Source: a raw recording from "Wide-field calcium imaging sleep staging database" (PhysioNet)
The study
A collection of widefield GCaMP recordings from 12 mice at 16.81 Hz, with each 10 s epoch scored by the authors as wake, NREM sleep, REM sleep or artefact.

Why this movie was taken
It is one recording of many, collected for sleep staging. This minute of mouse Ms2 was picked to hold a change of scored state if there was one, not for what it shows, and may be uneventful. The authors scored 0-30 s as NREM sleep and 30-60 s as REM sleep. One view shows the whole dorsal cortex, front apparently up; outside the brain is black. GCaMP reports calcium: mid-grey is baseline, white +1.5%, black -1.5%, one contrast throughout, set for this movie alone. The data are as the authors processed them. The whole-brain mean appears to have been removed, so shared slow waves are hidden and regions can look opposed. Single cells are not resolved. The 504 frames cover 0-60 s (about 0.12 s each), each the mean of 2, enlarged 4-fold. Spatial scale, genotype and GCaMP version are not given.

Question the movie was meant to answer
How is calcium activity distributed over the dorsal cortex from moment to moment, and does its pattern or timing differ between the scored states?

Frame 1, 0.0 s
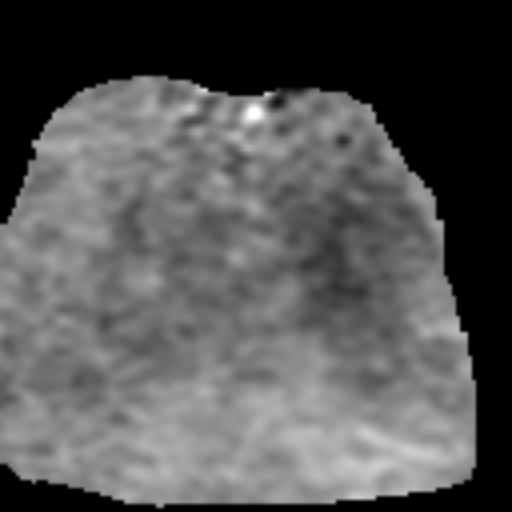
The dorsal cortex of a sleeping mouse fills the view: two hemispheres meeting at the midline, with motor and frontal areas in front, somatosensory areas in the middle and to the sides, and retrosplenial and visual areas behind. GCaMP, presumably in cortical neurons, brightens when calcium enters during firing, so each point pools many cells and their processes. In NREM sleep, other work shows that thalamocortical networks alternate between active and silent periods, sending slow waves across the cortex. In REM sleep, cholinergic drive rises while noradrenaline and serotonin fall, and activity becomes more regional. The recording asks whether these spatial patterns change when the scored state switches at 30 s.

The cortex is now in scored NREM sleep, with only modest regional differences. Calcium is relatively low in central, probably sensorimotor, cortex, much more so in one hemisphere than the other, and slightly high across posterior cortex. This may be one hemisphere's local silent phase or part of a travelling wave, but a single frame cannot show which. With the whole-brain mean apparently removed, the posterior rise may only mean less decline than elsewhere. The small, intense spot at the frontal midline is more likely vascular or edge signal than neuronal firing.

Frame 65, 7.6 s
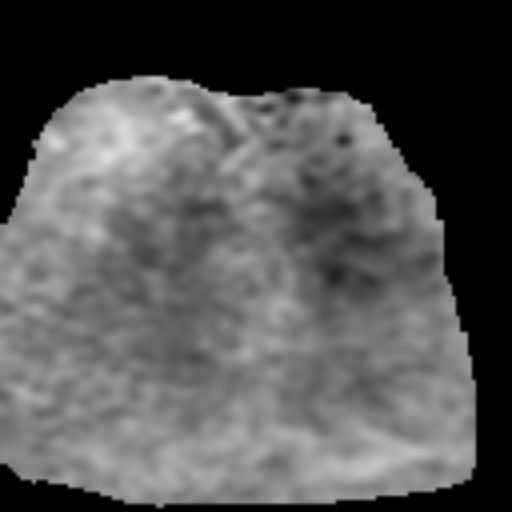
Sensorimotor cortex holds relatively low calcium in both hemispheres from the start, a bilateral arrangement within scored NREM sleep. Averaged over about 0.7 s, the hemisphere that began low stays near -0.4 to -0.7%, while its partner is shallower, at -0.1 to -0.5%. Both ease for about a second around 4-5 s and deepen again by 6 s. Callosal links and common subcortical drive probably couple these matching areas.

A deficit lasting over 7 s is too long for one silent phase or passing wave: NREM silent periods typically last a fraction of a second. More likely, slower changes in excitability, or in how often silent periods occur, lower the average; residual blood-volume signal could also contribute. Deeper single moments, as at 3.8 s, vanish by the next frame. Even fast GCaMP6f needs about 0.14 s to lose half its signal (PMC4177405), so such flicker cannot be read as firing.

Anterolateral, probably frontal motor, cortex of the partner hemisphere gains calcium from about 6.3 s and reaches +0.7% by 7.6 s, suggesting local recruitment. Medial posterior cortex dips slightly on both sides from about 7 s. The frontal midline spot flickers and shifts, supporting a non-neuronal source.

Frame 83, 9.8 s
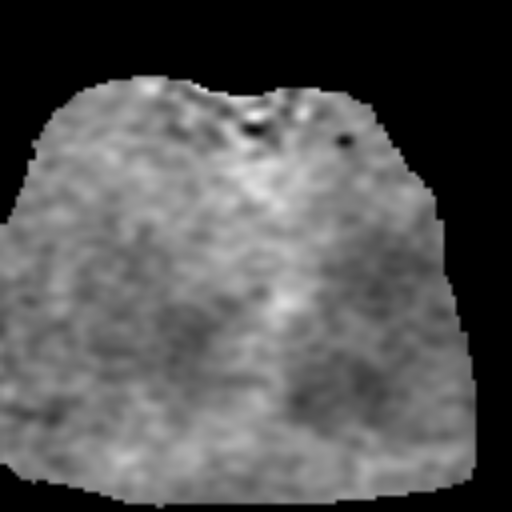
Medial cortex on both sides of the midline now holds relatively more calcium while the sensorimotor deficit loosens, still within scored NREM sleep. The strong deficit in the hemisphere that began low eases from about -0.6% at 7.5 s to -0.2% by 8.3 s, leaving a weaker, more lateral one. The anterolateral motor gain opposite has faded by 8.7 s, so it was a transient recruitment of about two seconds. A medial band strengthens from about 8 s to +0.5-0.6% near 9.5 s, spanning medial frontal/motor cortex and reaching back toward retrosplenial cortex, with no clear direction of spread. Medial areas are strongly interconnected and share thalamic input, so they probably became more excitable together. The sagittal sinus lies over them, however, so residual blood-volume signal could contribute.

Posteromedial, probably parietal or medial visual, cortex stays relatively low on both sides, more so in the initially low hemisphere, where it remains near its minimum at 9.8 s. Regional balance therefore shifts within one sleep state, with medial frontal cortex high while posterior cortex is low.

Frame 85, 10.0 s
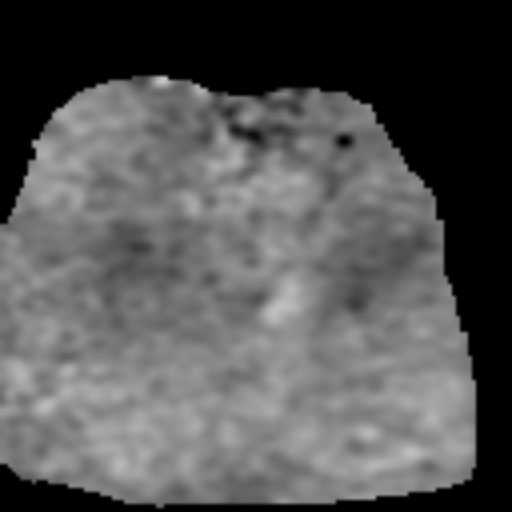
Posterior cortex abruptly regains calcium on both sides, still within scored NREM sleep. Between 9.8 and 10.0 s the posteromedial area of the initially low hemisphere climbs from about -0.5% to slightly above baseline, with visual cortex rising alongside it and a smaller gain in the partner. This ends a bilateral posterior dip that began near 7 s. Medial frontal cortex loses its advantage over the same step, so activity shifts from medial frontal toward visual and retrosplenial networks.

A rise this fast is within reach of GCaMP and too quick for blood volume alone, so renewed posterior firing probably contributes, perhaps through shared thalamic drive to both hemispheres. With the mean removed, part of the frontal fall may only register the posterior gain.

Sensorimotor cortex looks sharply lower on both sides at 9.9 s, but this follows a one-frame brightening at 9.8 s and has partly reversed by 10.0 s. It is no larger than the flicker seen earlier and gives no evidence of a local silent period. The compact midline spot stays, as expected if it is vascular.

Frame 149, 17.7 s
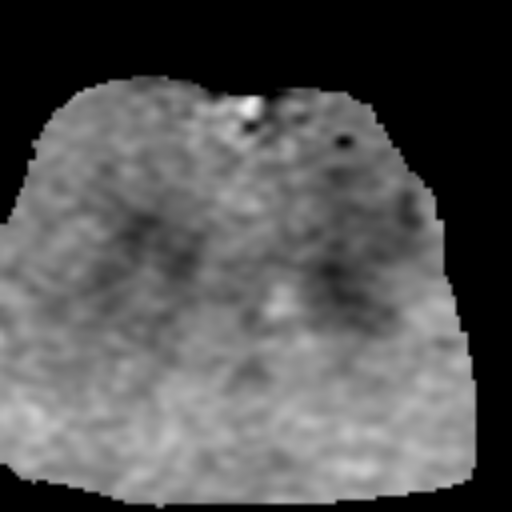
Sensorimotor cortex settles into a sustained, bilateral state of relatively low calcium, while the areas with relatively more calcium change around it, all within scored NREM sleep. The deficits are present throughout and deepen gradually, from about -0.3 and -0.5% near 10.7 s to roughly -0.7% on both sides by 15.5-16.3 s, usually stronger in the initially low hemisphere.

Frontal motor cortex is relatively high at 11.3-12.5 s, first in the partner hemisphere and then more on both sides, and drops back sharply at about 12.6 s. Parietal cortex is relatively low from about 11.5 to 15 s. A medial band returns at about 14.5-15.5 s, and visual and retrosplenial cortex stand out bilaterally at 16.3-17.7 s. This suggests large networks trading relative excitability over one to several seconds, probably through shared thalamic or neuromodulatory drive. No travelling wave is visible: areas rise and fall largely in place. With the mean removed, the posterior rise and sensorimotor fall may partly be one change, and slow blood-volume signal remains possible.

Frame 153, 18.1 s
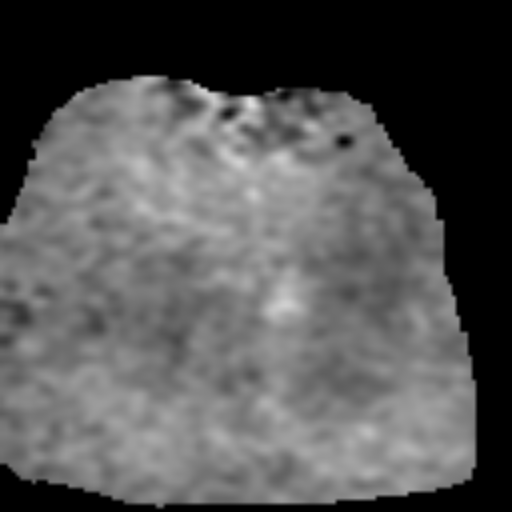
Frontal and central motor cortex on both sides gains relative calcium for a single moment as the sensorimotor deficit nearly disappears, still within scored NREM sleep. The deficit persists to 18.0 s, then at 18.1 s sensorimotor calcium is about 0.5% higher on both sides, visual and retrosplenial cortex has lost about 0.3%, and weak low patches remain farther back, toward parietal cortex.

The jump could be an active period recruiting motor networks on both sides, and blood volume alone could not change so fast. But it occupies one frame of about 0.12 s, and similar central-versus-posterior swings at 9.8 and 11.8 s reversed in the very next frame, faster than GCaMP normally loses signal. Measurement fluctuation or a brief movement is therefore at least as likely as firing. One step cannot show a NREM slow wave or any direction of travel, and the broad sensorimotor deficit that preceded it remains the better-supported state of this cortex.

A small paramedian patch in the initially low hemisphere stays high throughout, so it is not tied to this switch; it may be local activity or vascular signal.

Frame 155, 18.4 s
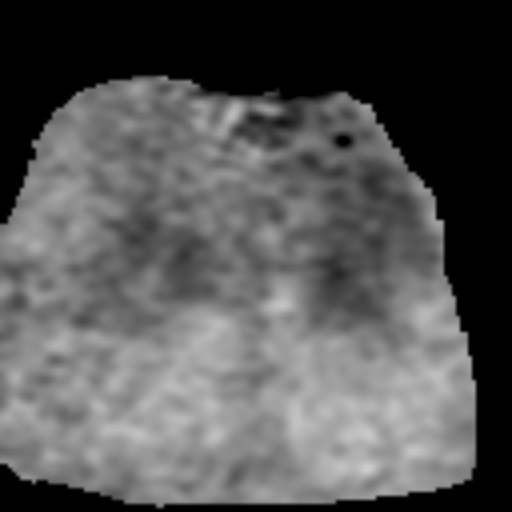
Sensorimotor cortex is again relatively low in calcium on both sides, so the slow pattern of scored NREM sleep was hardly disturbed. The deficits return fully by the next frame, at 18.2 s, near -0.5 and -0.65%, slightly stronger in the initially low hemisphere, and frontal motor cortex loses its advantage over the same step. Such a fall within 0.12 s is faster than GCaMP normally decays, which weakens the reading of the 18.1 s gain as an active period.

Posterior cortex, including parietal areas, looks brighter at 18.3-18.4 s, with a fairly sharp border against the sensorimotor deficit. This is within the frame-to-frame flicker around its already raised level, so frontal cortex followed by posterior cortex does not amount to a slow wave moving backward, and no front is seen crossing the cortex. What persists is the slow opposition itself: sensorimotor networks relatively quiet, visual and retrosplenial networks slightly more active.

The paramedian patch persists through both phases.

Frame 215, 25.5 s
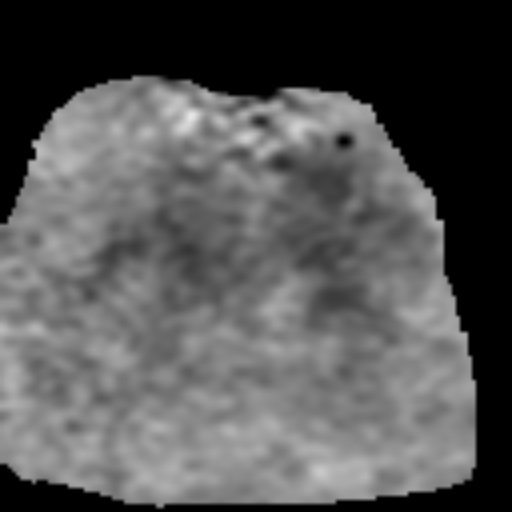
Sensorimotor cortex stays relatively low in calcium on both sides, so the slow pattern continues within scored NREM sleep. The side with the deeper deficit changes, however: at about 19.6 s sensorimotor and frontal cortex of the partner hemisphere falls and posterior cortex rises, and from then until about 23 s the partner is the lower side, near -0.7 against -0.5%. From 24 s the two sensorimotor cores are nearly equal, while the initially low hemisphere's deficit extends further forward into motor cortex. The asymmetry is therefore not fixed, as uneven GCaMP expression alone might make it. Shared thalamic or neuromodulatory drive probably sustains the pairing, while each hemisphere's local excitability varies.

Posterior cortex is broadly high from about 20 s, but by 25.5 s its advantage has weakened, while anterolateral frontal cortex is slightly high. In other mice, the pattern of high occipital and low sensorimotor activity also comes and goes in NREM sleep and becomes more frequent in the 20 s before REM (PMC9653484); its waning here gives no steady approach to REM. A row of spots along the midline at 19.6 s, soon faded, suggests sagittal-sinus signal.

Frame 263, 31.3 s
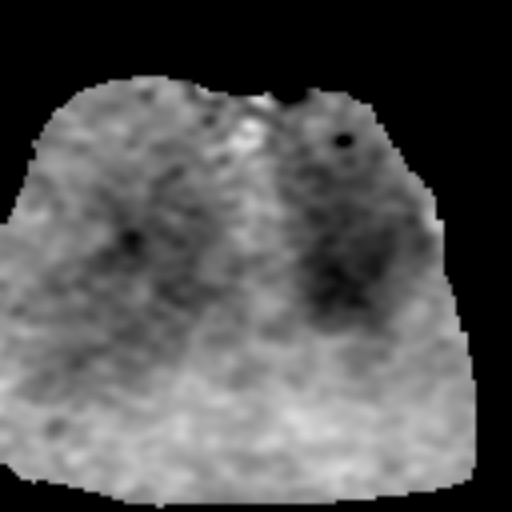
Posterior cortex rises and the sensorimotor deficit deepens together within about a second of the scored change to REM sleep. From 26 to 30 s sensorimotor calcium stays moderately low on both sides, near -0.4 to -0.7%, easing slightly after 29 s, while frontal areas and a medial frontal band (about +0.5% at 27.5-29.5 s) hold relatively more. At about 30.5 s paired retrosplenial and medial visual areas begin to rise, most in the initially low hemisphere, which goes from near baseline to +0.5% by 31.3 s. Its sensorimotor deficit deepens to nearly -1% and reaches forward into motor cortex; the partner's is shallower and stretches back and sideways, probably into posterior somatosensory cortex.

In other mice, REM sleep combines high retrosplenial and visual activity with suppressed motor activity, and this pattern gradually emerges across the NREM-to-REM transition (PMC9653484), so this is probably the cortex entering REM. A weaker version of the layout was already present in NREM sleep, and 10 s scoring cannot time the switch precisely. Subtracting a shared mean hides which region changed, and blood volume, which is large in sleep (PMC7758068), could add to the contrast.

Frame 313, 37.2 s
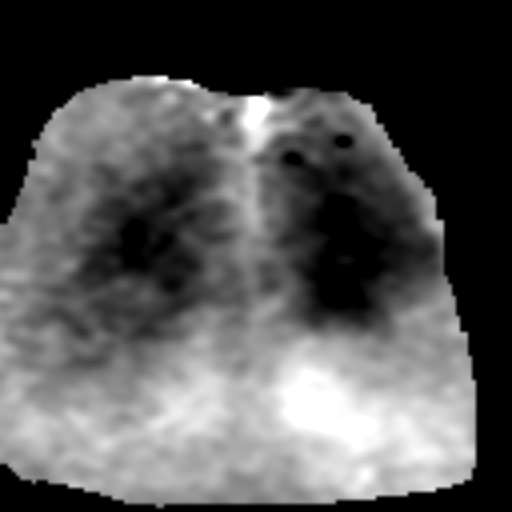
Posterior and sensorimotor cortex draw steadily apart and then jump to the strongest opposition yet, within scored REM sleep. Sensorimotor calcium falls over about five seconds, from roughly -0.7 to -1.0% in the partner and from -0.95 to -1.2% in the initially low hemisphere. Paired retrosplenial or medial visual areas brighten in place, distinctly from about 32.7 s, and more in the initially low hemisphere. At 37.1 s both trends jump by about 0.3-0.5% in one step: posterior cortex and a wider visual area brighten, and both sensorimotor deficits deepen and reach frontal motor cortex. Parts of both extremes exceed the display range, so their full size is not shown.

The slow growth fits the rising occipital and falling sensorimotor activity described in REM sleep (PMC9653484), where occipital activity also follows pontine waves and eye-movement bursts. A sudden pontine drive could produce the step, but neither waves nor eye movements are recorded here. The sensorimotor fall is faster than GCaMP usually decays, so part may be mean removal registering a posterior rise. A sharp midline stripe appears with the step, so sinus signal or a small movement may also contribute.

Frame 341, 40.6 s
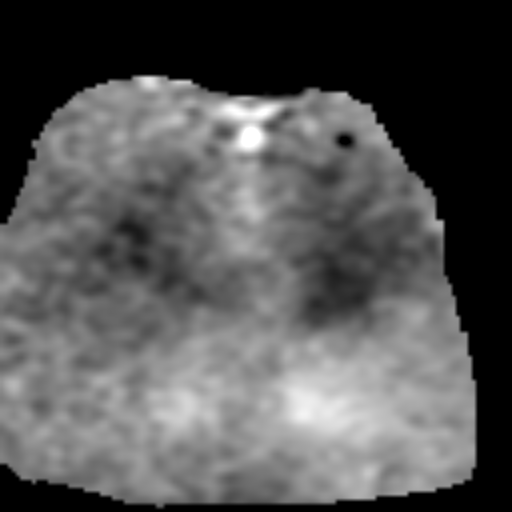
Posterior and sensorimotor cortex hold their strong opposition and then begin to relax within scored REM sleep. Paired retrosplenial or medial visual areas stay near their peak until about 39 s, always more in the initially low hemisphere, then fade in place, with a larger drop at about 40.4 s. Sensorimotor calcium stays near -1.3% on both sides until about 39 s and recovers only partly, to about -0.9%, by 40.6 s. Frontal motor cortex of the initially low hemisphere recovers most, from about -1.0 to -0.4%, leaving a deficit near the parietal border.

Fading without a moving front suggests that a shared drive to these networks waned, rather than a wave passing. Pontine waves are known to be followed by occipital activity in REM sleep (PMC9653484), so a fading cluster of them could do this, as could falling cholinergic drive; neither is measured, and slow blood-volume change fits too. The sharp midline stripe softens, but the frontal midline signal remains unusually high throughout, so a sinus contribution cannot be dismissed. REM activity here therefore varies in strength rather than forming a fixed map.

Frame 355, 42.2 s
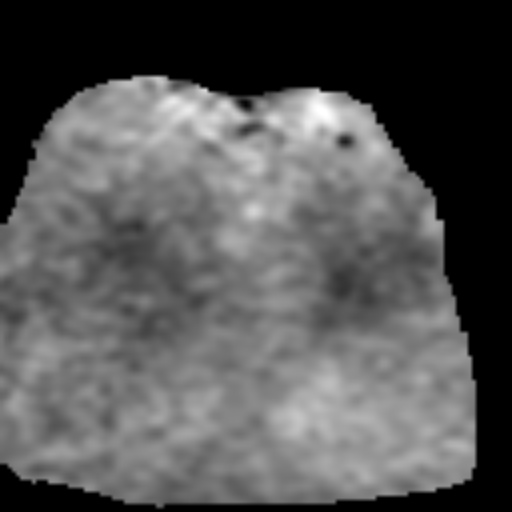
Posterior and sensorimotor cortex continue to converge over about two seconds, still in scored REM sleep. Apart from a small ripple at 40.5-40.8 s, the paired retrosplenial or medial visual areas fall steadily in place, from about +1.4% at 40.2 s to +0.6% by 42.1 s in the initially low hemisphere and from +0.9 to +0.2% in its partner. Sensorimotor cortex rises from about -1.2% to between -0.6 and -0.8%, leaving a core near the parietal border. Frontal motor cortex recovers more fully, and the frontal pole of the initially low hemisphere becomes distinctly high from about 41.2 s.

The ripple at 40.8 s is no larger than ordinary frame-to-frame variation, so it is not evidence of a separate posterior burst. The longer decline is slower than GCaMP decay and therefore follows a drive that is itself fading; a pontine or cholinergic source is a guess, and slow blood-volume change could also contribute. No front crosses the cortex. Sensorimotor cortex recovers less than frontal motor cortex, so these neighbouring motor-related areas do not simply follow one common signal.

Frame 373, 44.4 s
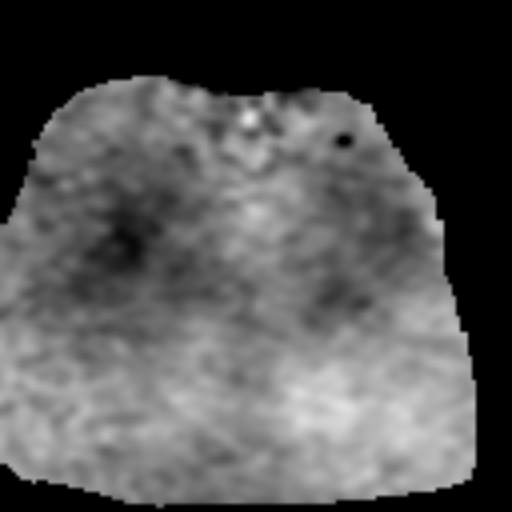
The two sensorimotor areas part company, still within scored REM sleep. Until about 43.5 s they are similarly low. From about 43.7 s the initially low hemisphere recovers, from about -0.65 to -0.3% by 44.4 s, while its partner stays low and deepens slightly toward -0.9 to -1.0%, with its deficit reaching forward into motor cortex. The rapid dips seen on both sides at 42.9 and 43.2 s are shared flicker that reverses from frame to frame and says little about firing.

One shared mean shifts both hemispheres equally, so mean removal cannot explain this new asymmetry. Local firing in one sensorimotor area has probably increased, or its blood-volume signal has changed, despite the callosal and thalamic links that normally couple the pair. Anterolateral frontal cortex of the partner also loses calcium.

The medial posterior area of the initially low hemisphere stays high throughout, at +0.5 to +0.9%, suggesting continued retrosplenial-visual recruitment between stronger episodes. A medial frontal band grows to about +0.5% by 44.4 s, though sinus signal may contribute.

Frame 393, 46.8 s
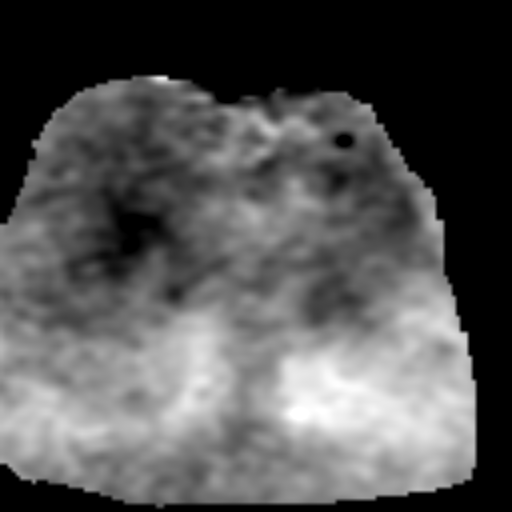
Posterior cortex rises into a second strong episode while one sensorimotor area stays low and the other recovers, within scored REM sleep. Paired retrosplenial or medial visual areas brighten in place from about 44.4 s, mostly within a second: the initially low hemisphere goes from +0.8 to about +1.2% by 45.1-45.4 s, and its partner from +0.4 to +0.7%. Visual cortex joins on both sides and parietal cortex climbs from about -0.2% to slightly above baseline. Frontal motor cortex falls bilaterally at the same time. The sensorimotor core of the partner remains near -1%, but that of the initially low hemisphere recovers to about -0.2 to -0.3%, leaving only weaker deficits farther forward and near the parietal border.

Growth without a moving front suggests a common drive to retrosplenial and visual networks, perhaps from the pons; slow blood-volume change could contribute. The midline between the posterior areas stays lower, so sinus signal is not the main source.

The posterior peak remains in the initially low hemisphere, but the deepest sensorimotor deficit is now in its partner. At 37.2 s both were broadest on one side, so the extremes are not locked within a hemisphere, which argues against simple local suppression of sensorimotor cortex by its posterior neighbour.

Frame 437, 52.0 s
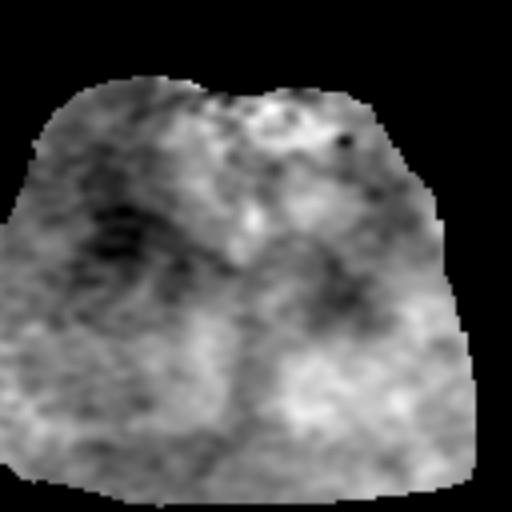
The second posterior episode is sustained for several seconds and begins to wane only at about 51.5 s, when medial frontal motor cortex rises, all within scored REM sleep. Paired retrosplenial or medial visual areas stay near +1.2 to +1.4% in the initially low hemisphere and +0.7 to +0.9% in its partner, strongest around 50.4 s. Pulses at 48.5 s and dips at 49.4 s are small ripples on this plateau. The partner's sensorimotor deficit deepens to about -1.1% from 49.5 s, while the posterior areas are as strong as ever, so the two remain opposed; the other sensorimotor area is only moderately low.

Between 51.3 and 52.0 s medial frontal motor cortex climbs from about -0.35% to +0.2-0.3% on both sides, with a fairly sharp border against the deficits behind it, as posterior cortex begins to fall. The frontal pole of the initially low hemisphere had already been raised at 49.5-50.3 s. Motor areas probably receive a changing thalamic or brainstem drive, perhaps linked to a phasic REM event, but no movement or pontine signal is recorded. The midline spot persists and may be sinus signal, and fine striping at 52.0 s hints that slight movement adds to the contrast.

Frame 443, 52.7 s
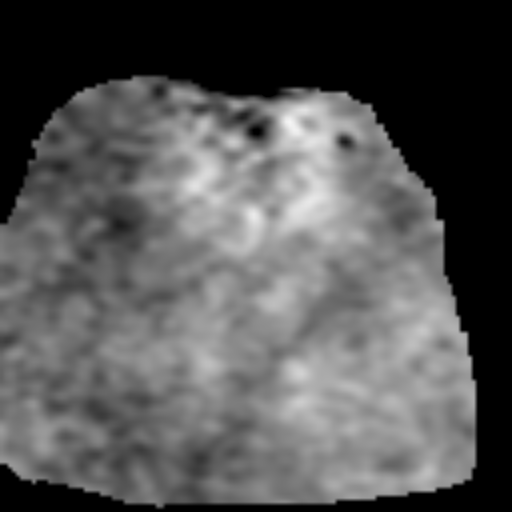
Sensorimotor cortex loses part of its relative deficit on both sides while medial frontal motor cortex stays high, still within scored REM sleep. Ignoring frame-to-frame flicker at 52.2-52.4 s, the change comes at about 52.5 s. The partner's deficit eases from about -0.9% to between -0.65 and -0.45%, leaving a lateral remnant, and the initially low hemisphere reaches roughly baseline. Retrosplenial and visual areas lose part of their advantage over the same steps, mostly in place, but stay above baseline, while paired frontal motor areas strengthen.

The posterior-sensorimotor opposition can therefore shrink without frontal recruitment ending, which fits a partly separate motor drive. The step is too quick for blood volume alone and probably includes renewed sensorimotor firing, though mean removal leaves open how much is posterior decline, and only two frames are available after it. Frontal elevation has now lasted about a second while the striping varies, so movement alone is unlikely; the reshaping midline spot still suggests sinus signal.

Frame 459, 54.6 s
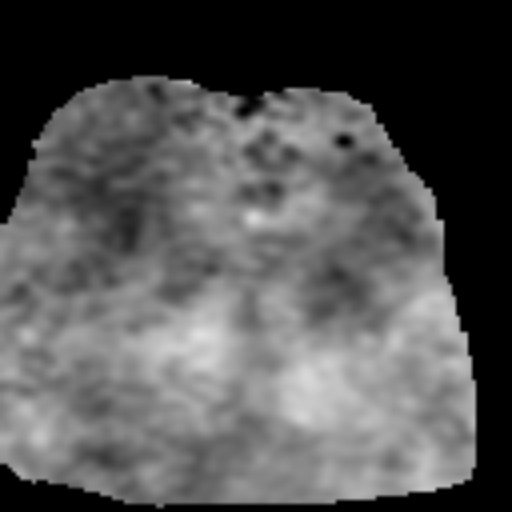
Frontal motor cortex gradually gives up its advantage while medial posterior cortex stays moderately active, still in scored REM sleep. Averaged over about half a second, frontal motor cortex falls from nearly +0.4% at 52.7 s to +0.2-0.3% around 53.3-54 s and about +0.1% by 54.6 s. The retrosplenial or medial visual areas hardly change over the same time, near +0.7% in the initially low hemisphere and +0.3-0.4% in its partner. The partner's sensorimotor deficit eases slowly, from about -0.6 to -0.4%, and the initially low hemisphere stays near baseline until a slight return near the parietal border at 54.6 s.

Brighter posterior moments at 53.3 and 54.6 s, and frontal ones at 54.0 s, are brief and about as large as the flicker seen throughout. They do not show these networks trading activity. The slower frontal fade without a matching posterior gain instead suggests that motor areas follow a partly separate drive, perhaps thalamic or brainstem. No travelling front appears. The midline spot survives the motor decline, again suggesting sinus signal.

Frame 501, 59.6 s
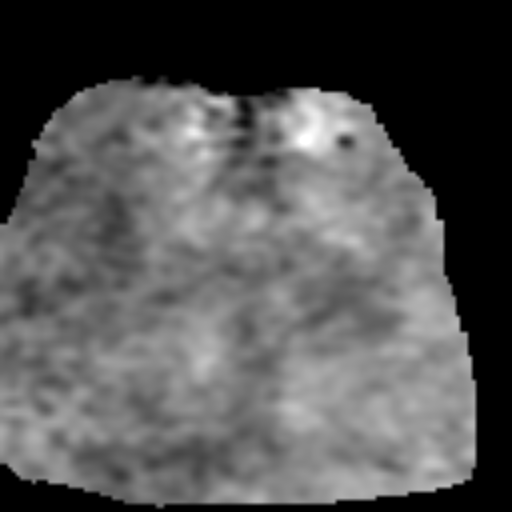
Posterior cortex goes through a third strong episode, during which the frontal poles become active, still in scored REM sleep. Contrast is weakest near 55.2 s, when the initially low hemisphere's medial posterior area is still at about +0.6%. The paired retrosplenial or medial visual areas rise in place from about 56 s and peak near 57 s, at about +1.1 and +0.8%, spreading into visual cortex. Frontal motor and sensorimotor cortex fall together at that point, with the deepest deficit again in the partner hemisphere. The posterior areas then fade slowly through 58.8-59.6 s as the deficits ease.

At about 57.8 s the frontal poles rise abruptly and stay high, most strongly in the initially low hemisphere, where lateral sensorimotor cortex also gains, while posterior cortex remains raised. Frontal and posterior activity can therefore overlap. The intense frontal-pole patches flank a sharply dark midline, however, so sinus signal or slight movement may add to them.

Posterior activity thus waxes and wanes around a raised level, which fits pontine or cholinergic drive of varying strength, but neither is recorded. Overall it is stronger and more focal in scored REM than NREM, whereas the sensorimotor deficit spans both. One transition alone cannot establish a state difference.

